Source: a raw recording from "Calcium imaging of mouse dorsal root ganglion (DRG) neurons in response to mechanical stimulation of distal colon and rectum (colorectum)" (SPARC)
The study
The authors remove the mouse colorectum with its spinal nerves and T12 to S1 DRGs still attached, keep them in Krebs solution at 32–34°C, stimulate the colorectum mechanically and then chemically, and map which DRG neurons respond.

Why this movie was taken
It is one of many routine recordings, not chosen for its content. It shows the T13 DRG of a male mouse, 13.5 weeks, saline group. VGLUT2 sensory neurons express GCaMP6f (brighter when calcium rises). The stimulus, read from the file name, is probably graded colorectal distension (15 to 60 mmHg); onset times are not recorded. "lyr2" may mean a focal layer, but this is not stated. Top: widefield fluorescence, reduced in size. Bottom: the same field, aligned, showing each spot's rise over its baseline relative to its surroundings (black none, white 4%), lightly smoothed. It hides field-wide changes; movement, focus shifts or debris can light it up, and rings or crescents are probably dust. The 180 frames are one in 10 of 1800, so brief events can be missed. No time stamps (complete recordings last about 30–35 s) or scale. Few of a ganglion's neurons serve the colon.

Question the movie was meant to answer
Do any neurons in this ganglion change their calcium signal during the recording, and if so, where and when?

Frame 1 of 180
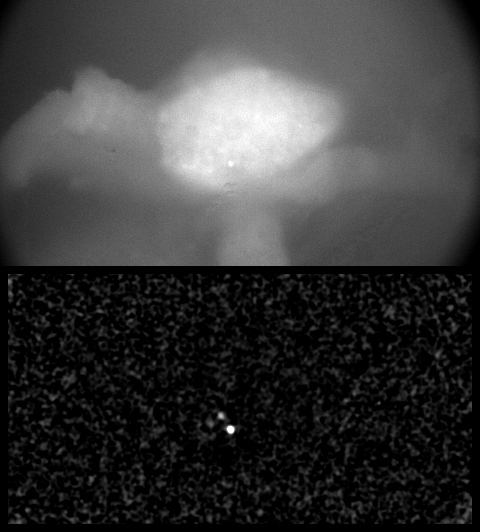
The T13 dorsal root ganglion holds the cell bodies of sensory neurons, each with one axon that splits into a branch to peripheral tissue and a branch to the spinal cord. From other work, a minority of neurons at this level reach the colorectum through the lumbar splanchnic nerves. Stretch of the gut wall opens mechanically gated channels in their endings, and spikes travel up the axon. When spikes invade the soma, voltage-gated calcium channels open and GCaMP6f brightens, so the ganglion reports which VGLUT2 neurons fire. Distension, if that is the stimulus, tests which ones respond and at what pressure.

The ganglion is the bright, mottled oval between dimmer attached tissue, probably nerve or root. Most of its neurons show no local calcium rise, and their glow is resting GCaMP6f plus tissue background. One soma near the ganglion's margin already stands out in the raw image and is well above its own baseline. A weaker rise marks a probable neighbour, and a third spot is barely above noise. The strong cell may be firing spontaneously, responding to a stimulus already under way, or injured and loaded with calcium. Because it is elevated at the outset, its onset was missed; whether the signal decays or repeats should help separate these possibilities.

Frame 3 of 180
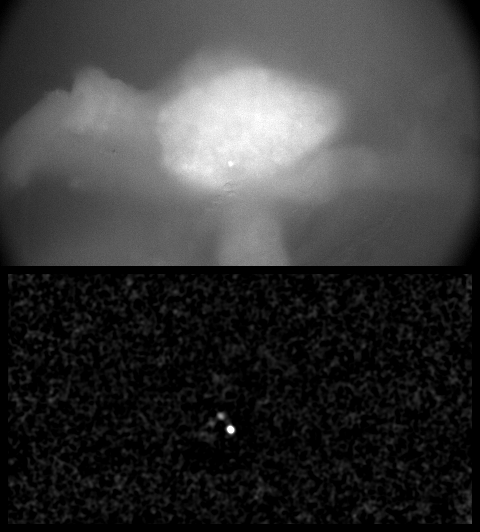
The strongly active neuron keeps its calcium raised, and its probable neighbour holds a weaker rise; no further cell clearly joins them. If the whole recording lasts 30–35 s, this interval is only about 0.4 s. In other neurons, somatic calcium and GCaMP6f take from a few tenths of a second to seconds to fall after firing, so continued spiking, slow clearance after an earlier burst, and calcium overload all still fit. The strong cell also saturates the 4% scale, which would hide a modest decline.

The third, faint spot stays in nearly the same place, which makes random noise less likely than I first suggested. It may be a weakly active or deeper soma, though light scattered from its neighbours or slight tissue movement could also produce it. The rest of the ganglion shows no local recruitment, so any activity visible so far is confined to this small cluster.

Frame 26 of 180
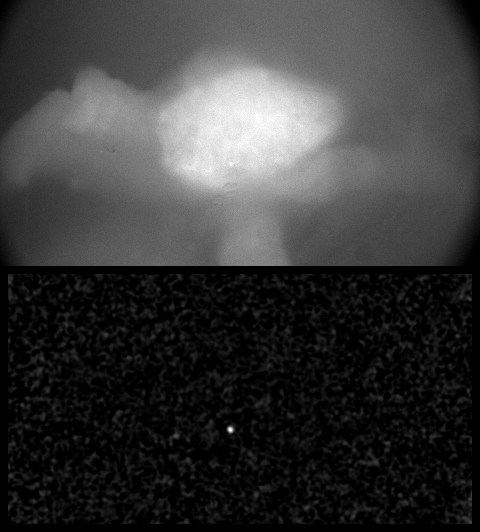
The small active cluster is winding down, with its members following separate time courses. The strongest neuron loses about half its calcium rise over roughly 4 s: its soma dims in the raw image, though it remains clearly elevated. That slow fall favours reduced firing followed by calcium pumping and buffering, and weakens stable calcium overload; some continued spiking could still be slowing the decline.

The probable neighbour fades within the first 1–2 s, while the third spot strengthens before it too fades. Their opposite courses make scattered light a poor explanation for the third spot, so it is probably another soma.

A separate cell farther along the same margin brightens within about 0.7 s, stays up briefly and falls towards noise, as expected for a short burst of spikes. About 3 s after the first burst began it fires again, more weakly, and is fading once more at the end. A fainter, diffuse rise deeper in the ganglion comes and goes twice, perhaps an out-of-focus soma. This staggered activity could be spontaneous or reflect differing afferent responses; without stimulus timing, neither is established.

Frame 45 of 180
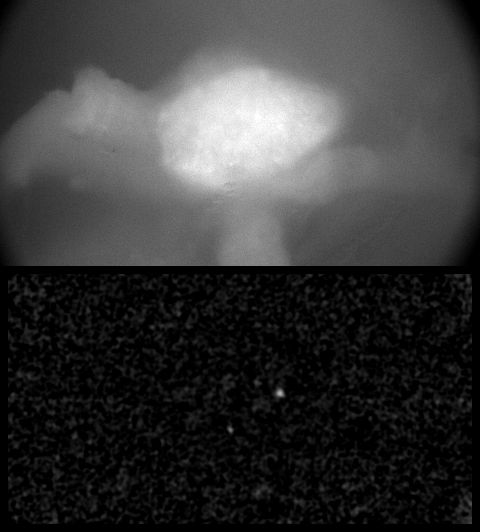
The first strong neuron fires again before it clears most of its calcium, while two neurons in the ganglion's interior take turns. The strong cell's decline reverses for about a second, its soma brightening in the raw image as well, and only then resumes. By about 8 s into the recording the soma barely stands out and its rise is a small fraction of the starting level, but still above noise. A renewed rise followed by clearance argues against calcium overload and fits a cell that keeps firing in bursts.

One interior neuron brightens over about a second, falls almost to noise over the next second, then rises again, the second peak building about 2.5 s after the first. Two separate transients suggest repeated short spike bursts. Its neighbour switches on as the first transient fades, holds a weaker rise for over a second, then subsides as the second begins. Their alternation makes shared tissue movement unlikely, but does not show that they influence each other. Repeated bursts could be ongoing spontaneous firing or responses to gut contractions or distension; the missing stimulus timing leaves this open.

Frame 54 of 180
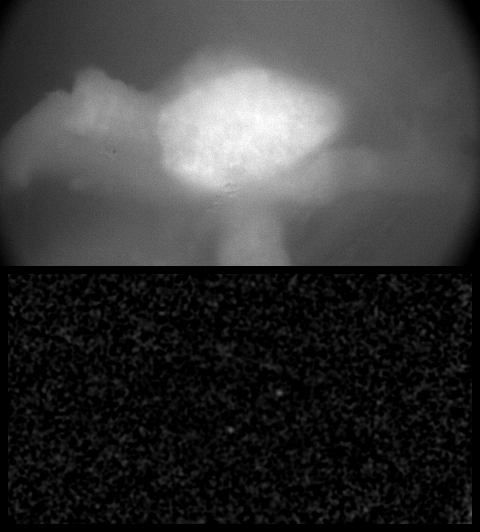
The interior neuron that fired twice is now clearing calcium from its second burst, while the first strong marginal neuron fires once more. The interior cell's rise stays strong for the first few tenths of a second, then falls to about half over the next second or so. Its first transient neared baseline in about a second, so this burst probably contained more spikes, or a few late spikes slow the recovery.

The smaller active spot, several soma widths away, lies where the first strong neuron was, so it is that cell rather than a newcomer. Its rise drops almost to noise, recovers within about 0.5 s, then weakens again: a short burst in a neuron that has been active since the start. The two cells' opposite timing argues against a shared movement artefact.

A diffuse glow over the nerve or root trunk disappears as the whole ganglion slides slightly in the field, so it reflects the tissue's position rather than axonal calcium. A distension step or gut contraction pulling on the nerves could cause the slide, though that is a guess. No new neuron joins.

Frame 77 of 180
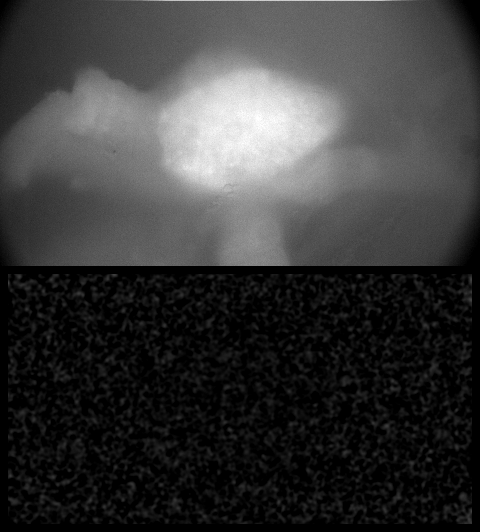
Three neurons fire again within about 0.5 s of one another, a fourth follows weakly, and the ganglion then falls locally quiet. The first strong marginal neuron and the twice-firing interior neuron both brighten from a faint rise. The third, beside the marginal one, is its probable neighbour from the start of the recording. They fire about a second after the ganglion slid and while it stays displaced, so a shared trigger such as a distension step or gut contraction is plausible. All three had fired before the slide, however, so chance overlap of ongoing bursts remains possible.

The two marginal neighbours then take turns. The first falls as the second peaks, and about half a second later the first rises again while the second weakens. Movement or scattered light would rarely produce this reversal, so they are probably separate cells firing repeated short bursts. The interior cell declines, and as it reaches noise its neighbour, which alternated with it before, gives a brief weak burst.

By the end all four have returned to or near noise, suggesting that firing stops and calcium is cleared, with no sign of lasting overload. The ganglion has not slid back, so the silence would fit adaptation or a pause in spontaneous firing better than the end of a stimulus.

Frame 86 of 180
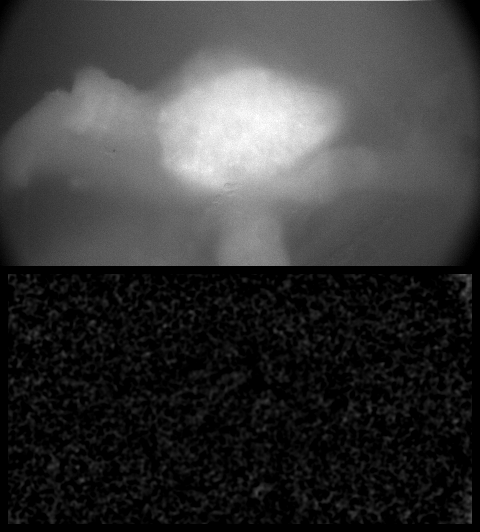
The ganglion stays locally quiet for roughly another 1.6 s: none of the previously active neurons fires detectably again, and no new soma clearly joins. The last remnants of the earlier rises sink into noise, so calcium has stayed cleared. This fits a real pause in firing, although a single spike may raise somatic calcium too little to detect here.

Midway, the whole ganglion slides back to about where it lay before, roughly 5 s after it first shifted. The trunk glow and bright field corners return with that position, and a faint streaky rise appears in the interior beside a darker patch. None has a soma's compact shape, so these are displacement rather than firing. In this type of preparation colorectal distension is given in 5 s steps [PMC6513768], so the slide out and back probably marks one step, transmitted through the attached gut and nerves; no pressure record confirms it. If so, firing stopped about a second or more before the step ended, which points to adaptation or a chance pause rather than loss of the stimulus.

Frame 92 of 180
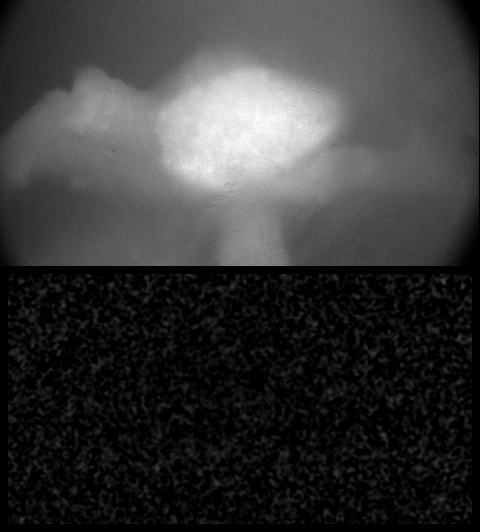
The ganglion remains locally quiet for about another second. None of the neurons that fired earlier brightens again. The interior neuron that had peaked three times, a little over 2 s apart, has now been without a new burst for more than 5 s, which argues against a fast, regular rhythm in that cell. Adaptation or irregular spontaneous firing both still fit.

A faint, irregular rise lingers in the ganglion's interior beside a darker patch, then vanishes with the trunk and corner glow in the last few tenths of a second. They vanish because the ganglion abruptly slides again, in the same direction as before and farther, less than 2 s after it slid back. Their shared disappearance confirms that they follow tissue position and are not separate cells clearing calcium. A second slide of this kind suggests that a new, stronger distension step is beginning, though a gut contraction could pull in the same way. No neuron has responded yet.

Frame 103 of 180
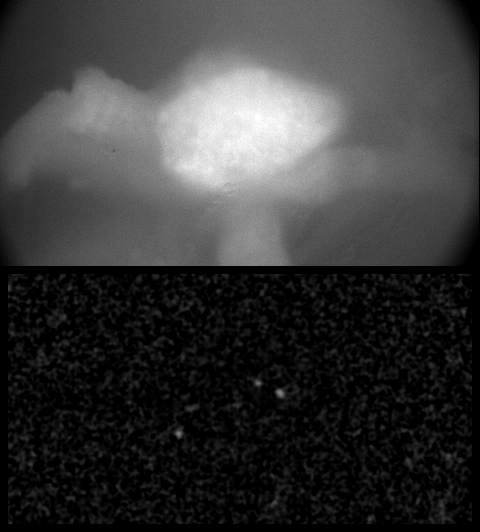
The ganglion's pause ends after roughly 3 s as a few neurons begin loading calcium again. The interior soma that fired twice early on leads: about 0.4 s after the ganglion slid, a faint rise appears there and builds over roughly 1.2 s. That slow climb fits repeated spikes, each adding calcium faster than the cell clears it. In the last 0.4–0.5 s its close neighbour, which alternated with it before, and the far cell along the margin, which fired near the start, also brighten. They are too far apart to be one cell's scattered light, so this again permits a shared trigger.

The ganglion stays displaced throughout, so a distension step may be driving them, and gradual recruitment would suit afferents with different thresholds. Only the leading neuron belonged to the three that fired together earlier, however, and each of these cells has also been active before any clear slide. Chance bursts could therefore look similar.

A weak streak near the earlier marginal cluster and faint patches over the trunk and field edge follow the tissue shift. Their diffuse shapes differ from the compact somata.

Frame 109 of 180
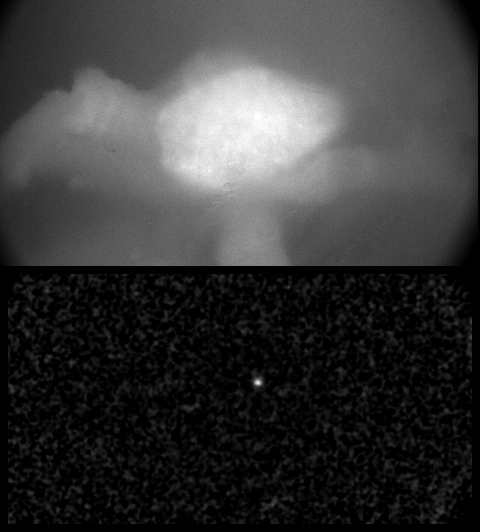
Firing narrows from three neurons to one over about a second. The distant marginal soma drops to noise within roughly 0.4 s, fitting a very short burst, perhaps only a few spikes, although slight movement could also produce so brief a rise. The brighter of the two interior neighbours declines more slowly and is almost at noise by the end. Meanwhile the other, which joined weakly, climbs steadily and is now the only clear active cell. Such a sustained climb suggests that it keeps spiking, so calcium enters faster than pumps and buffers remove it.

The neighbours' opposite courses make movement a poor explanation for the climbing cell's rise. They also weaken my suggestion of threshold-ordered recruitment by rising pressure: an early responder should keep firing as pressure climbs, unless it adapts quickly. Afferents adapting at different rates to one stimulus, or independent spontaneous bursts, both fit better. No additional soma clearly joins.

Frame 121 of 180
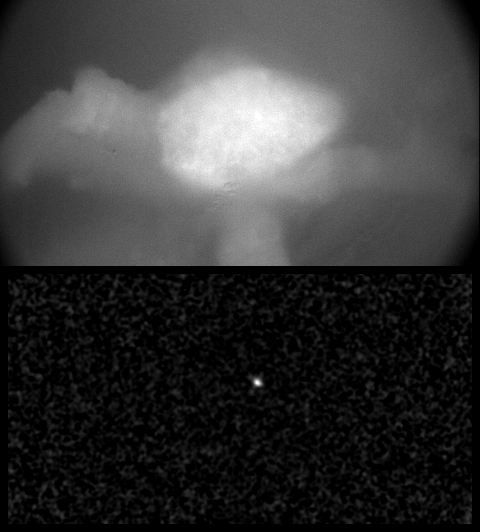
The single active interior neuron holds its calcium high for about 2 s, while its neighbour and the distant marginal soma sink to or stay at noise. Its rise nearly stops climbing and settles into a rough plateau, with fluctuations too small to count as separate bursts. Earlier short transients in this ganglion fell to near noise in about 1–2 s, so the plateau probably reflects continued spiking, with calcium entry about balanced by pumping and buffering. Slow clearance alone should have produced a visible fall, and there is none in the map or in the soma's raw fluorescence, though early calcium overload is not excluded.

A steady plateau would suit a slowly adapting stretch-sensitive afferent under maintained distension, and the ganglion stays displaced for almost all of this time; ongoing spontaneous firing fits too. A faint glow at the field's edge comes and goes without altering the cell's compact rise, which further weakens tissue shift as its cause. No new neuron clearly joins, so any maintained stimulus is detectably driving only this one here.

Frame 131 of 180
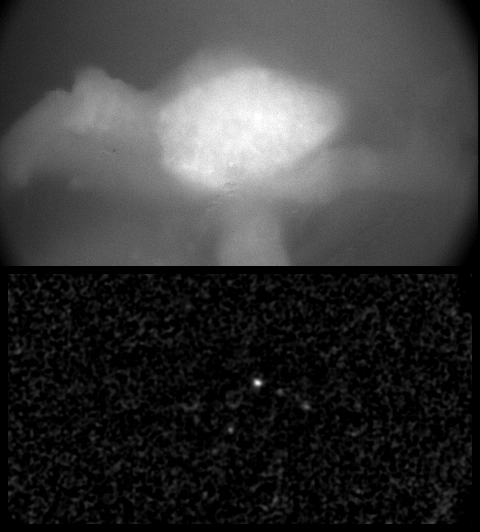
The sustained neuron keeps its calcium high for roughly another 1.8 s even though the ganglion slides back and then shifts again, while other cells begin to fire weakly around it. Its plateau now lasts nearly 4 s with no clear decline. The slide back comes about 5 s after the second shift began, as expected at the end of a 5 s distension step, yet the neuron does not switch off. That weakens maintained pressure as its only drive and favours ongoing or after-discharging spikes; overload also remains possible.

Around mid-interval, two faint rises appear between this cell and the ganglion margin: its close neighbour, which fired before, and a stronger, more lasting one nearer the margin, probably a new soma. Another compact spot, on the other side of the active cell, strengthens for under a second and then sinks to noise. The first strong marginal neuron gives a small rise and then a second, clearer one at the end.

The ganglion shifts again, farther than before, only in the last few tenths of a second, bringing streaks over the trunk and a ring. Most of these weak rises began earlier, so the shift did not trigger them.

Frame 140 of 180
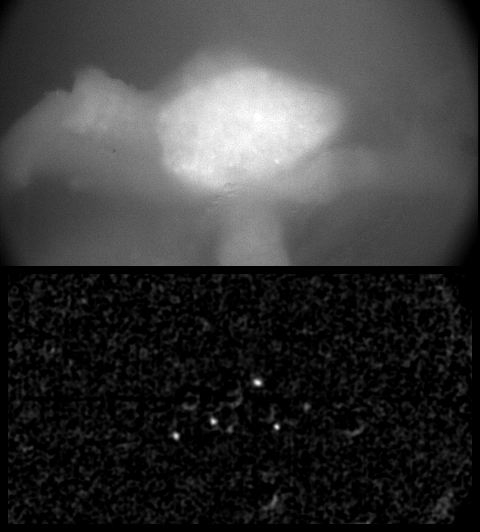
The ganglion now has its broadest activity so far, as neurons join the sustained cell in sequence over about 1.6 s. The first strong marginal neuron strengthens within about 0.5 s, then fades as a close neighbour, the third spot of the opening cluster, climbs. Those opposite courses make movement a poor explanation, so it was a real, short burst. In roughly the last 0.9 s, two more somata load calcium quickly, one near each end of this margin: the far-end cell that has fired before, and a near-end cell not clearly active until now, which also stands out in the raw image. The sustained cell stays high, and the weaker cell across from it persists faintly.

Four widely spaced strong neurons make shared drive more plausible than before. The crescents and streaks follow from the ganglion's new position, reached just as this sequence began and held since, at the largest displacement so far. A stronger distension step could both move the preparation and recruit afferents with different thresholds. That is a guess: conduction delays alone seem too short for this spread, several of these cells also fired before, and overlapping spontaneous bursts remain possible.

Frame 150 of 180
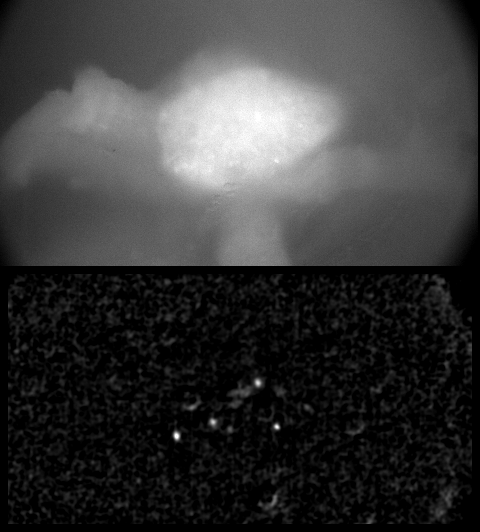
Four marginal neurons lose some calcium and then fire again almost together, while the cells across from them fade. The two end cells dim over about 0.7 s, so their first bursts were short. The one farther from the sustained cell then reloads and stays high; the other, still visible in the raw image, recovers moderately and brightens strongly only in the last 0.4 s. The marginal cell between them declines for about a second and then climbs again, and the first strong marginal neuron beside it gives a brief, weaker burst. All four turn upward within about 0.6 s. The ganglion holds its displaced position throughout with no fresh shift, so movement does not explain this timing; shared drive is plausible, as is chance overlap of irregular bursts.

The long-sustained neuron finally weakens, which would argue against overload. However, it blurs as a diffuse streak grows beside it, so a focus or tissue change may account for part of the drop. That streak lacks a soma's compact shape, and I would not count it as a new responder.

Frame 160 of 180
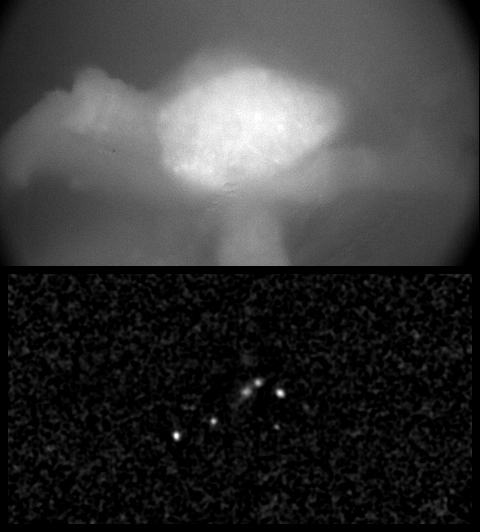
Activity is moving between neurons: one loads calcium strongly while the recently reactivated cell at the near end of the margin clears it. The loading soma, beside the long-sustained neuron, is the interior cell that burst twice early on; it starts barely above noise and climbs over about 1.2 s, then stays high, which suggests repeated spiking. The near-end cell falls mainly over about 0.7–0.9 s and fades from the raw image, so its second burst was also short. The far end cell and the marginal cell between them remain raised, probably still firing.

The streak I declined to count condenses into a compact rise beside the sustained neuron and now nearly matches it, so it is probably a separate, perhaps deeper, soma. In the last few tenths of a second the ganglion slides back, about 5 s after its largest shift began, and the crescents and edge glow fade with it. These rises persist, which weakens tissue shift as their cause. The sustained neuron does not recover as the tissue settles, so its decline is probably real, from slower firing or adaptation. Staggered responses to a maintained stimulus fit, as do overlapping spontaneous bursts.

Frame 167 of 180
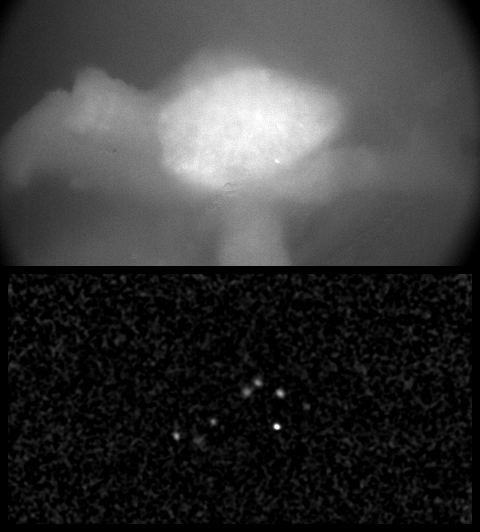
The near-end marginal neuron fires its strongest burst just after the ganglion slides back, while the other active cells clear calcium. Its rise goes from barely above its last trough to the top of the 4% scale in about 0.4–0.5 s and holds for roughly another 0.7 s, and its soma reappears in the raw image, so the calcium increase is real. Its last three bursts peaked roughly 2–2.5 s apart, which could be a loose intrinsic rhythm or a response to repeated gut contractions; three events cannot decide.

The far-end cell, the marginal cell between them and the soma beside the long-sustained neuron all decline gradually, probably as firing slows and pumps remove calcium. The sustained neuron and its deeper neighbour weaken more slowly. If the slide back marks the end of a distension step, their joint decline is what loss of drive would produce. The near-end cell's burst would then have to be an off-response or independent firing, so a single shared drive cannot explain all of them.

A faint compact rise beyond the near-end group persists and may be another weakly firing soma. A diffuse patch near the far-end cell, clear only at the end, is less certain.

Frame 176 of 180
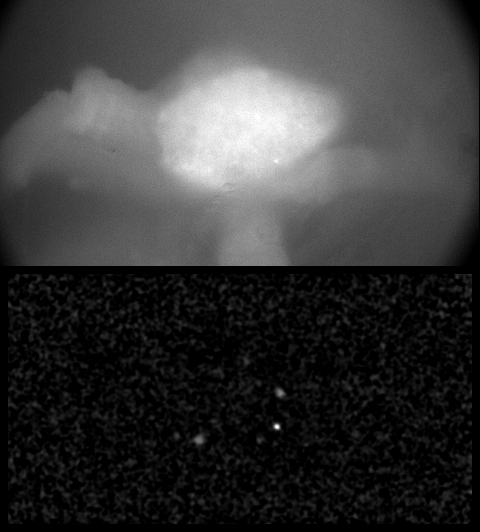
The long-sustained neuron finally clears its calcium, while firing shifts to a few other cells. After roughly 13 s of elevation, it and its deeper neighbour fade together, and both are near noise by the end. This recovery argues strongly against calcium overload and fits firing that slowed and stopped, through adaptation or loss of drive. The far-end cell and the marginal cell between the ends also sink to or near noise.

The patch beside the far-end cell that I called less certain strengthens within about 0.4 s and persists as that cell fades, so it is probably a separate, out-of-focus soma.

The near-end neuron dims over about a second, then partly recovers in the last 0.5 s, as does the interior soma closest to it. Renewed spiking is likely, about 2 s after the near-end cell's third burst began, which weakly supports a loose rhythm. The ganglion does not move again here, so this renewed firing needs no displacement. The shared timing permits a common trigger, but the other cells' decline argues against uniform drive. The faint spot beyond the near-end group disappears.

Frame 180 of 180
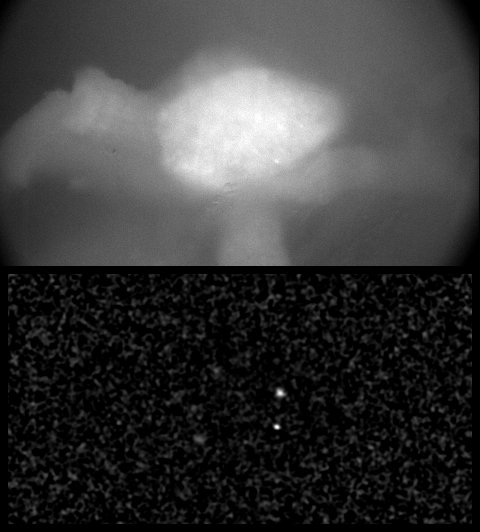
The recording ends with two neurons still strongly active. Over the last 0.7 s or so, the interior soma closest to the near-end neuron, the one that burst twice early on, keeps loading calcium, climbing from a moderate rise to a strong one, so it is probably still spiking faster than it can clear calcium. The near-end neuron stays high without a clear new burst and is still visible in the raw image. They recovered together, but only one now continues to climb, so any common trigger drives them unequally, and independent firing fits as well. The ganglion has not moved, so neither needs a new pull on the nerves.

The out-of-focus soma at the far end fades slowly, as its firing probably wanes, and its weak neighbour sinks towards noise. A faint interior patch changes shape and place, so I would not count it as a new responder.

Overall, a small number of neurons fired in staggered, often repeated bursts, and one stayed elevated for about 13 s before recovering. The ganglion's slides give a probable stimulus clock, but bursts also began before, between and after them. This shows local activity, not that these neurons serve the colon or responded to distension.

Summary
Sensory neurons in this T13 ganglion probably fire spikes that invade their somata, open calcium channels and brighten GCaMP6f. Pumps and buffers then clear the calcium. Times assume a 30–35 s recording.

At the start, one marginal neuron was already active beside two weaker ones. It faded over about 8 s, but fired again several times on the way and afterwards; the smaller spot in frame 54 is this cell. An interior neuron fired two short bursts, alternating with a neighbour. Around 10–11 s the first marginal neuron, its neighbour and that interior neuron fired together; the interior neighbour followed weakly, and the ganglion was then locally quiet for about 3 s.

From about 18 s, that interior neighbour raised its calcium and stayed elevated for roughly 13 s before recovering. From about 24 s, activity became broadest, with staggered bursts along the margin, mostly in cells that had fired before. Two neurons were strongly active at the end; the interior one is the early twice-firing cell.

The ganglion also slid slightly in the field three times, at frames 51–81, 91–120 and 130–159, farther each time and for about 5 s. The two other distension recordings of this ganglion show slides at the same frames, one of them with an earlier movement at about frames 11–41, whereas a mucosal shear recording shows one long displacement. Since this type of preparation uses 5 s steps of 15, 30, 45 and 60 mmHg [PMC6513768], the slides probably mark the later distension steps.

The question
Yes: roughly ten neurons, plus one or two weak candidates, changed their local calcium signal, while most of the ganglion did not. Frame 1 shows the initial marginal cluster, frame 54 two fading cells, frame 109 the sustained interior neuron alone, frame 150 several cells spread from margin to interior, and frame 180 the last two strongly active cells. The ganglion's overall brightness varied by under 1%, so no large shared change was hidden.

The movie answers where and when clearly for the strong, compact rises. Weak or diffuse rises may be deep somata or tissue movement, and brief events may be missed. It does not show that these cells responded to distension or serve the colon. Cells were active before any clear slide, bursts began about as often outside the inferred steps as within them for the time available, and the strongest near-end burst followed the last step. In the shear recording of the same field, somata at two of these positions (the twice-firing interior cell and the weak one nearer the margin) were active too, so ongoing firing or afferents sensitive to both stimuli remain possible.

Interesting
1. One neuron stayed elevated for about 13 s, through the end of one inferred step and all of the next, while many other bursts rose and fell within 1–2 s. This could reflect after-discharge or ongoing firing more easily than simple slow adaptation to pressure. I am confident in the different durations, but not in the cause. Repeated, timed distensions with single-fibre recording from the same neurons would test it.

2. The near-end marginal neuron's bursts peaked about 2–2.5 s apart, with a partial recovery after a similar interval, continuing after the ganglion slid back. This could be an intrinsic rhythm or rhythmic gut contraction. Confidence in a rhythm is low, given so few events. Longer full-rate recording with intraluminal pressure, before and after blocking contraction or cutting the splanchnic nerve, would separate these.

3. The broadest recruitment began with the largest slide, and several cells declined once it ended. The strongest step might recruit high-threshold afferents, the ganglion itself might be mechanically disturbed, or bursts might overlap by chance. The timing of the slides is clear; the link to firing is a guess. Synchronised pressure records, repeated trials, a calcium-insensitive reference dye and gentle displacement of the ganglion alone would test it.

